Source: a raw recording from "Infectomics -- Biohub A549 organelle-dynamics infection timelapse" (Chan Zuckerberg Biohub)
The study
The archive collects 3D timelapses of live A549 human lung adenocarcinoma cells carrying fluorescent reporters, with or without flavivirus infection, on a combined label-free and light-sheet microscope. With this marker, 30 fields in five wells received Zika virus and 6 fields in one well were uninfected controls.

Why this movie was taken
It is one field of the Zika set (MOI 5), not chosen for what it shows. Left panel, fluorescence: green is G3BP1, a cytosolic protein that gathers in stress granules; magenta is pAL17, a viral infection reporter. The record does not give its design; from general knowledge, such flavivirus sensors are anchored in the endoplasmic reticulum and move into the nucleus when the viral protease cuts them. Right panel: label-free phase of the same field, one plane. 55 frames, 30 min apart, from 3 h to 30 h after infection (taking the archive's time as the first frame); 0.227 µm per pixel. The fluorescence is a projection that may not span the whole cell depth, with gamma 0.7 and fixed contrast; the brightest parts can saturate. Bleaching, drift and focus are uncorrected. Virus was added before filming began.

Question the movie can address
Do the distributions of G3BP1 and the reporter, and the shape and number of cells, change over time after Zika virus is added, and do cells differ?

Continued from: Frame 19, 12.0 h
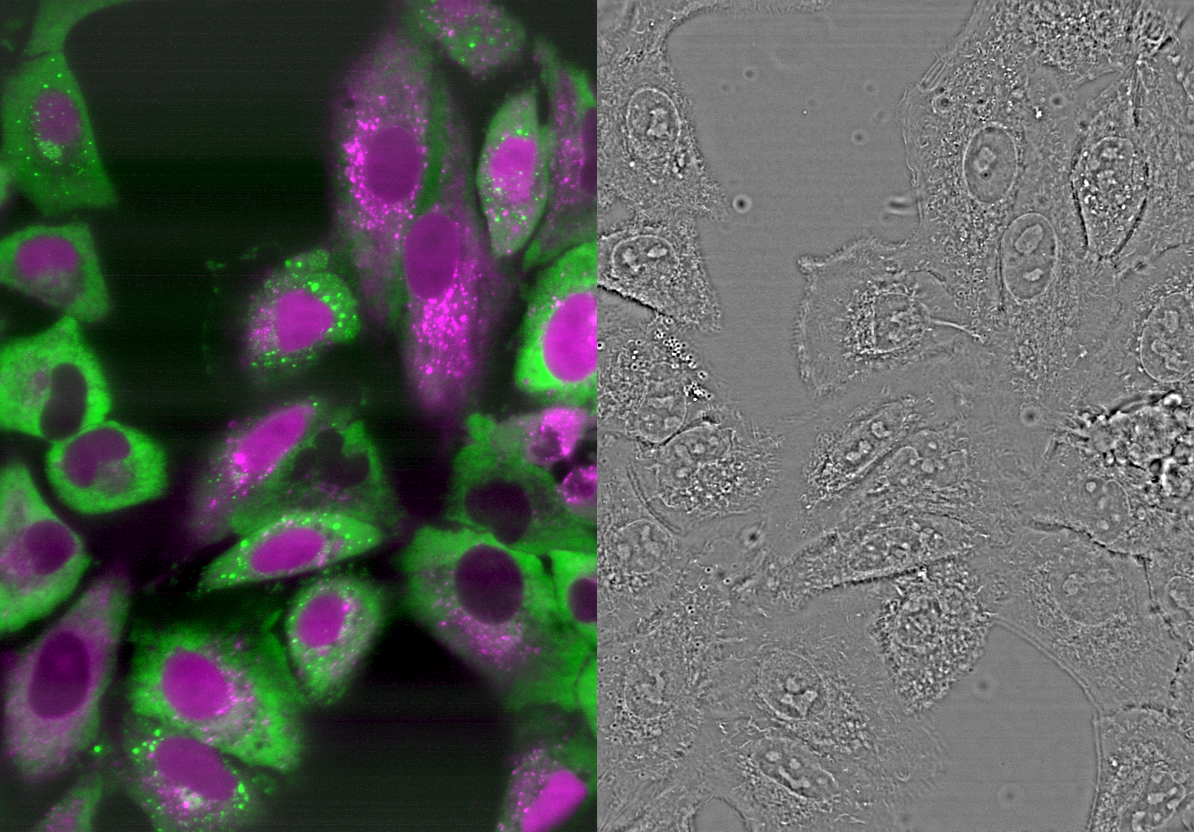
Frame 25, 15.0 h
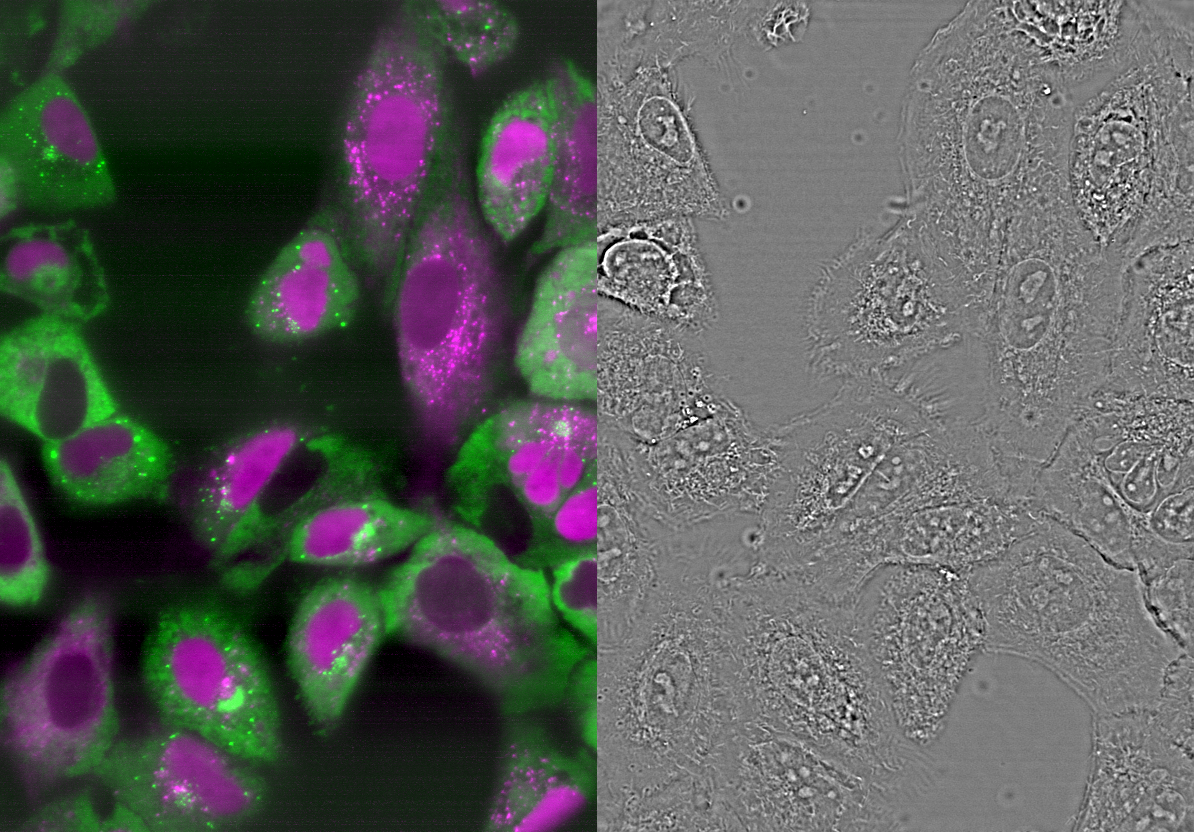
Several responder cells now gather G3BP1 beside the nucleus, probably around viral replication compartments. The upper cell of the bottom-left pair first forms scattered foci at 14.0 h together with a bright juxtanuclear patch; in two small cells with strong nuclear pAL17 near it, similar patches build by 14.0–15.0 h beside indented nuclei. Zika can recruit G3BP1 to its double-stranded RNA in other work [PMC6613768]; merged granules or an aggregate remain possible. Foci in the lower bottom-left cell and the upper central daughter fade abruptly between 12.5 and 13.0 h and then partly return, so these assemblies can dissolve.

The upper cell of the pAL17-rich pair gains nuclear pAL17 from about 12.5 h without dividing, nearly doubling by 15.0 h, while its sister stays flat. It joins the undivided cells with probable reporter cleavage.

The blebbed right-margin cell respreads by 12.5 h with a nucleus that becomes multilobed, beside a second bright nucleus, favouring defective mitosis over death. Above it, another cell loses most nuclear pAL17 between 14.0 and 15.0 h as G3BP1 fills that area. It stays spread and its nuclear outline persists, so a leaking nuclear envelope is likelier than mitosis; Zika protease can cleave nucleoporins in other cells [PMC7354628].

A left-margin cell loses cytoplasmic G3BP1 around large clear spaces from 14.0 h, suggesting vacuolation, known in Zika cytopathology.

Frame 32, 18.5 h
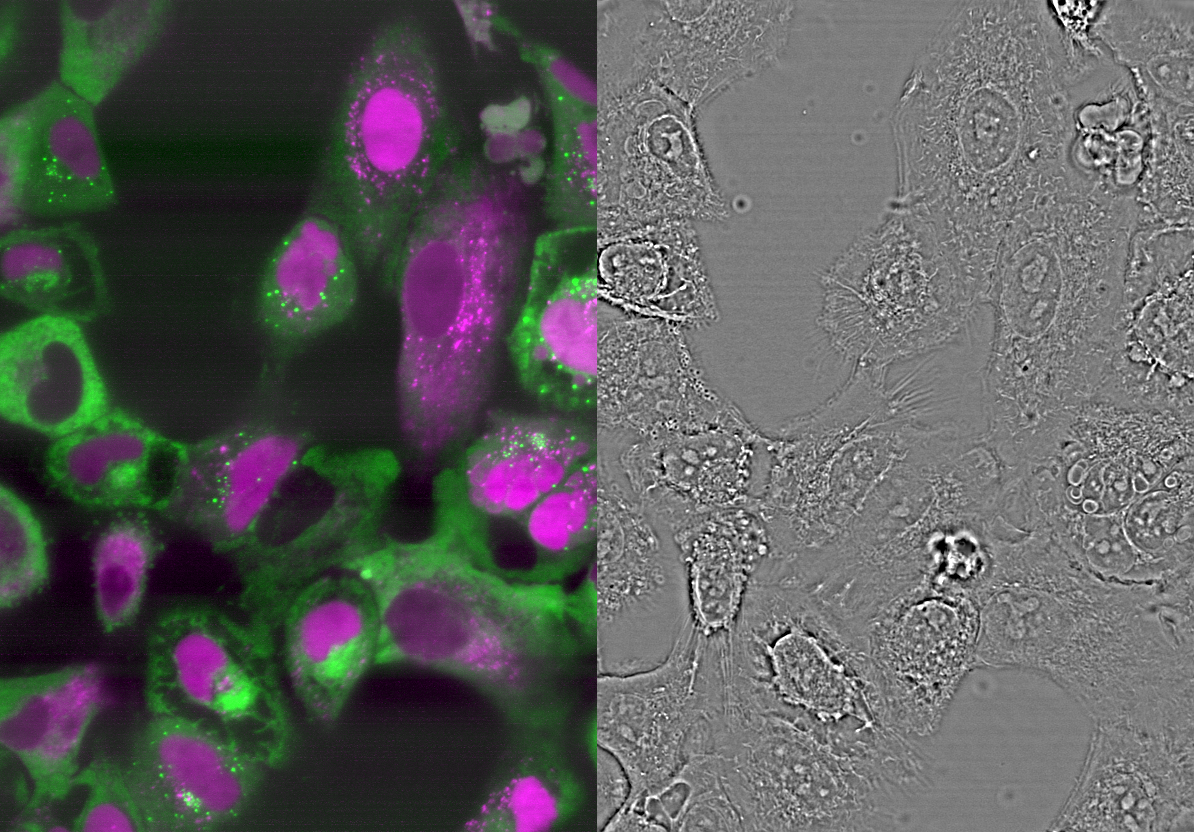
Infected-looking cells now begin to die. The small central cell with juxtanuclear G3BP1 is intact at 16.0 h but a shrunken, blebbed remnant by 17.0 h; the small oval cell, one of the first two to form foci, blebs between 17.0 and 17.5 h and fragments by 18.5 h. Both had strong nuclear pAL17, and the speed and blebbing suggest apoptosis, though no marker confirms it.

In surviving responders, juxtanuclear G3BP1 enlarges against the nucleus while clear spaces open around it, especially in the upper cell of the bottom-left pair. This fits expanding perinuclear viral membranes and ER-derived vacuoles. The vacuolated left-margin cell survives, so vacuolation need not mean rapid death.

The right-margin cell with the leaking nucleus recovers nuclear pAL17 by about 16.0 h without forming daughters, and at the same time its G3BP1 gathers into many large foci that last to 18.5 h. Its nuclear barrier was therefore only briefly lost.

The upper pAL17-rich cell's nucleus brightens as its puncta thin, strengthening the case for cleavage; its sister still lags. A low-nuclear-pAL17 cell at lower left divides by 17.0 h, and one daughter migrates away.

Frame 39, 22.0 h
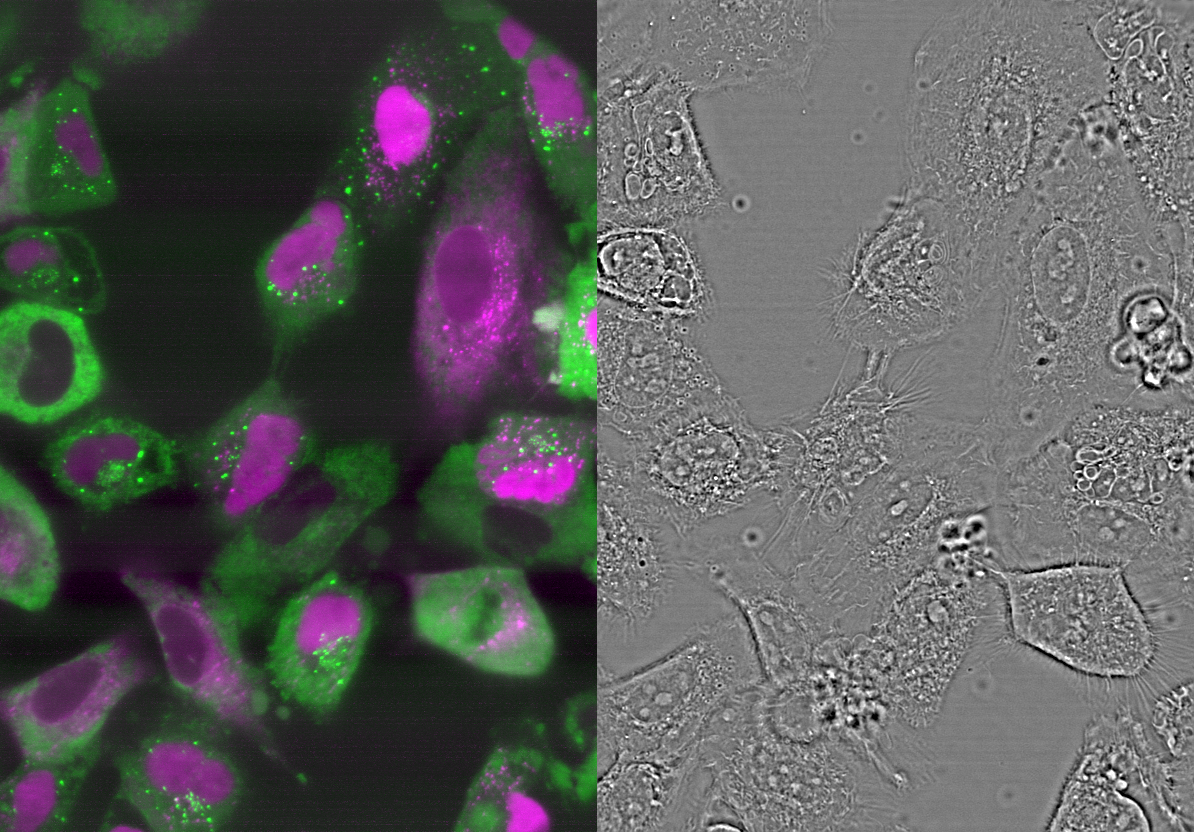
The juxtanuclear G3BP1 patches prove reversible. The upper cell of the bottom-left pair and a small neighbour, both with strong nuclear pAL17, lose them together between 19.0 and 19.5 h, arguing against a fixed aggregate. Their fates then differ: the upper cell is a rounded, blebbed body without nuclear pAL17 by 20.0 h and later fragments, probably apoptotic. Its neighbour survives, and G3BP1 there reappears as discrete foci by 19.5 h. The right-margin cell whose nucleus had briefly leaked blebs from 19.0 h and loses its clear nuclear boundary by 20.0 h.

A dark-nucleus central cell, diffuse at 20.0 h, contains many scattered foci at 20.5 h; they lie closer to the nucleus at 21.0 h and are gone by 21.5 h, a cycle of about an hour. This fits stalled mRNAs resuming translation. Such transient foci need not require detectable reporter cleavage; early infection or signals from neighbours could explain them. The upper pAL17-rich cell acquires about fifty foci between 21.5 and 22.0 h, following its nuclear gain, while its sister still lags.

The broad cell below centre retracts between 21.5 and 22.0 h, with G3BP1 around a dark chromosome band, so mitosis continues alongside death.

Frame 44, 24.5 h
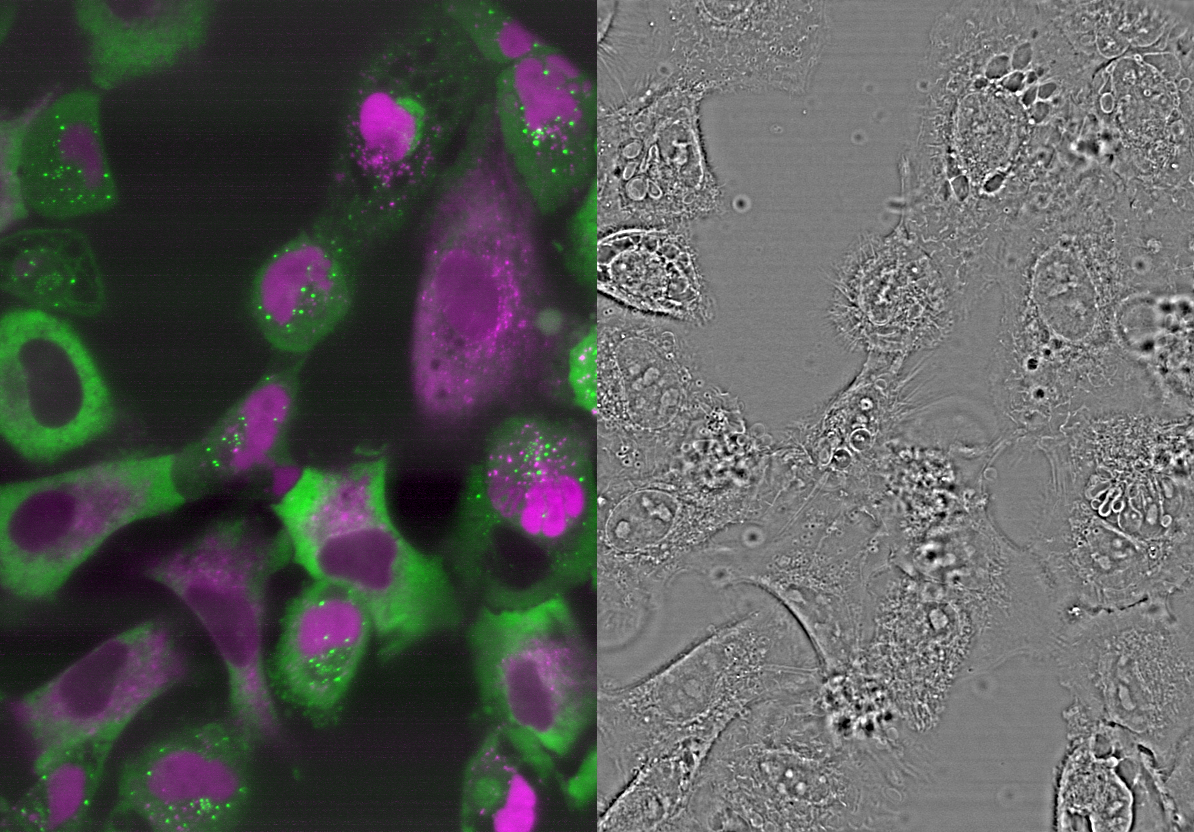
Virus-like remodelling, death and division now run side by side, with different timing in each cell. The upper pAL17-rich cell shows the clearest sequence: after its nuclear gain and foci, a juxtanuclear G3BP1 patch forms from about 23.0 h and indents the nucleus, while clear vacuoles open around it by 24.5 h. This fits expanding viral ER membranes. Its sister still lags.

Two cells collapse within about 30 min each, probably by apoptosis: the foci-bearing left-centre cell by 22.5 h and the dark-nucleus central cell, which had cleared its foci by 21.5 h, by 23.0 h. The second shows that death need not follow detectable reporter cleavage, and that losing foci did not mean lasting recovery. Another dark-nucleus cell forms scattered foci between 22.5 and 23.0 h; they thin but persist at 24.5 h.

The vacuolated left-margin cell loses about half its remaining nuclear pAL17 between 22.5 and 24.5 h as G3BP1 rises slightly over the nucleus, suggesting a leaky nucleus. It keeps its outline and its shifting G3BP1 foci without rounding or blebbing, so death is not established.

The mitotic cell divides by 22.5 h, and its diffuse-G3BP1 daughters spread, one into space left by the central death.

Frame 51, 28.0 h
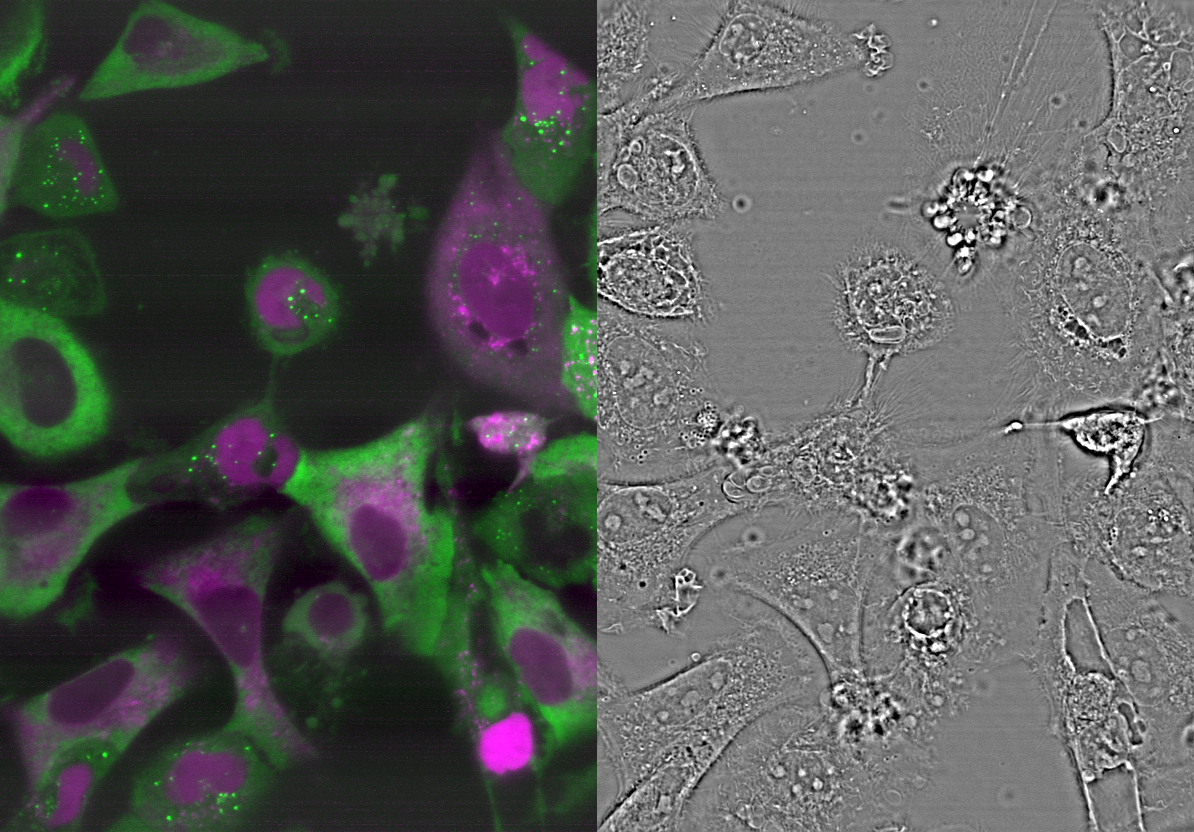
Cell death now overtakes division: three cells with strong nuclear pAL17 collapse, and I see no mitosis. The right-margin cell with a lobed nucleus is intact at 26.0 h but blebbed by 26.5 h and a compact body by 28.0 h. The upper pAL17-rich cell keeps its vacuoles and juxtanuclear G3BP1 until 27.5 h, then shrinks into a blebbed remnant within 30 min. Its full sequence (nuclear gain, foci, remodelling, abrupt death) fits infection ending in apoptosis, though no marker confirms it.

The foci-bearing cell below centre contracts and blebs at 26.5 h, but then dies differently. By 27.0 h it loses its foci, leaves G3BP1-containing fragments on the substrate, and then dims while its nucleus stays outlined, suggesting membrane leakage and a more lytic death. The bottom-right cell, whose nucleus holds the brightest pAL17, stays attached while large clear spaces enclose its nucleus, so extreme vacuolation does not kill at once.

The sister of the upper cell now responds in G3BP1 but not in the reporter. It forms about thirty faint foci from 25.5 h and opens perinuclear vacuoles, yet its nuclear pAL17 stays flat and only matches its cytoplasm, which has dimmed. Cleavage is therefore not shown there. Low-nuclear-pAL17 neighbours mostly keep diffuse G3BP1 and stay spread; one migrates in from the top edge.

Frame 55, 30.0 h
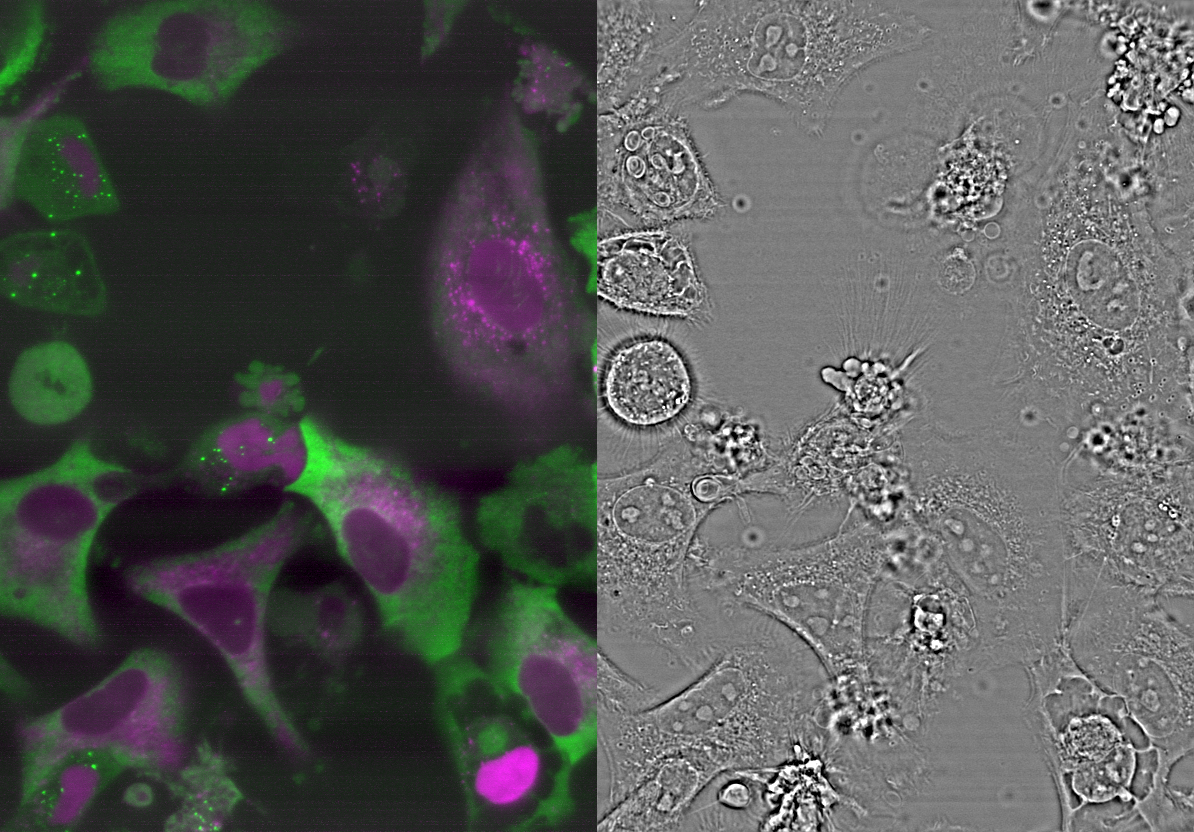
Death outpaces division as filming ends, falling mainly on cells with G3BP1 foci and strong nuclear pAL17. The bottom-edge cell rounds by 29.0 h and blebs by 29.5 h; the upper-right corner cell and the upper central daughter are intact at 29.5 h but blebbed by 30.0 h, probably apoptotic.

The upper pAL17-rich cell's remnant inflates balloon-like blebs at 29.0 h, then loses nearly all fluorescence by 29.5 h, consistent with plasma membrane rupture (secondary necrosis). The cell dying below centre swells a pale bubble beside a shrinking nucleus, supporting lysis.

Uncleaved-looking cells fare differently. A dark-nucleus cell at right loses its foci by 30.0 h and stays spread. The surviving pAL17-rich sister likewise loses its foci between 28.5 and 29.5 h, without a nuclear gain, and its perinuclear vacuoles shrink. Both suggest that a G3BP1 response and some vacuolation can reverse, at least for a time. The G3BP1-bright left-margin cell rounds by 30.0 h around a dark central band, probably metaphase, so division has not ceased. Uninfected fields of the same experiment grow crowded with few dead bodies and no nuclear reporter gain, which makes infection the likely cause, although they come from one well.

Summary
Zika translates its RNA at the ER, where viral protease acts and membranes are rebuilt. The host cell can arrest translation or decay its mRNA, with G3BP1 condensing into foci, and may eventually die. From 3 to 10 h, G3BP1 stayed diffuse and cells kept moving and dividing (5.0, 6.5 and 8.0 h). From about 9 to 13 h nuclear pAL17 rose in several undivided cells, probably reporting viral protease. At 10.5 h two separate cells formed G3BP1 foci within 30 min, and more followed by 12 h, mostly cells with strong nuclear pAL17. Foci faded and returned in some cells and persisted in others. Stress granules made through PKR are plausible, but A549 cells answer double-stranded RNA mainly with small RNase L-dependent bodies [PMC7008361], and the movie cannot separate them. From about 14 h some responders gathered G3BP1 beside indented nuclei and opened clear vacuoles, probably around remodelled ER. Blebbing collapse began at 16–17 h and outpaced division by 28–30 h; a few cells dimmed or swelled as if lysing. One cell showed nuclear pAL17 gain (from 12.5 h), foci (22 h), juxtanuclear G3BP1 (23 h), then collapse at 28 h. Many low-nuclear-pAL17 cells stayed spread, and one was rounded, probably in metaphase, at 30 h.

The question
The movie answers partly. Distributions, shape and number clearly change, and cells differ. G3BP1 is diffuse at 3.0 and 6.5 h, focal in selected cells at 12.0 and 22.0 h, and still mixed at 30.0 h. Nuclei start at about 0.7 times their cytoplasm in pAL17, but several undivided cells exceed it two- to threefold by 12–15 h, while others, such as the lower pAL17-rich cell, never rise. Divisions add cells early; blebbed remnants replace several by 30.0 h, although migration across the field edges prevents a net count. Two uninfected fields of the same experiment keep the baseline ratio and diffuse G3BP1 and become crowded with few dead bodies, so infection is the likely cause. They come from one well, and without a viral marker the state of each cell is inferred.

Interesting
1. Juxtanuclear G3BP1 patches dissolved together in two neighbouring cells at 19.0–19.5 h; one then died, the other formed discrete foci. The patches may be dynamic condensates near replication sites rather than fixed aggregates. I am moderately sure of reversibility, unsure of identity. Test with photobleaching recovery, then staining for dsRNA, NS3 and eIF3.

2. Cells without detectable reporter cleavage also formed foci. In one dark-nucleus cell they appeared at 20.5 h, cleared by 21.5 h, and the cell collapsed by 23.0 h; in another they lasted from about 23.0 h until the last frames and the cell survived. Early infection or signals from neighbours could explain them, and stress granules or RNase L bodies could form them. The events are clear, their cause uncertain. Test with single-cell viral RNA staining, conditioned medium with virus inactivated, and PKR- or RNase L-knockout cells.

3. The pAL17-rich pair, possibly sisters, diverged completely: one gained nuclear pAL17 from about 12.5 h and died by 28 h, while the other showed no nuclear gain, made faint foci only at 25.5–29.0 h, cleared them and survived to 30 h. Viral dose or host state may set this. The divergence is clear, their kinship uncertain. Test by tracking many sister pairs with a viral RNA reporter.

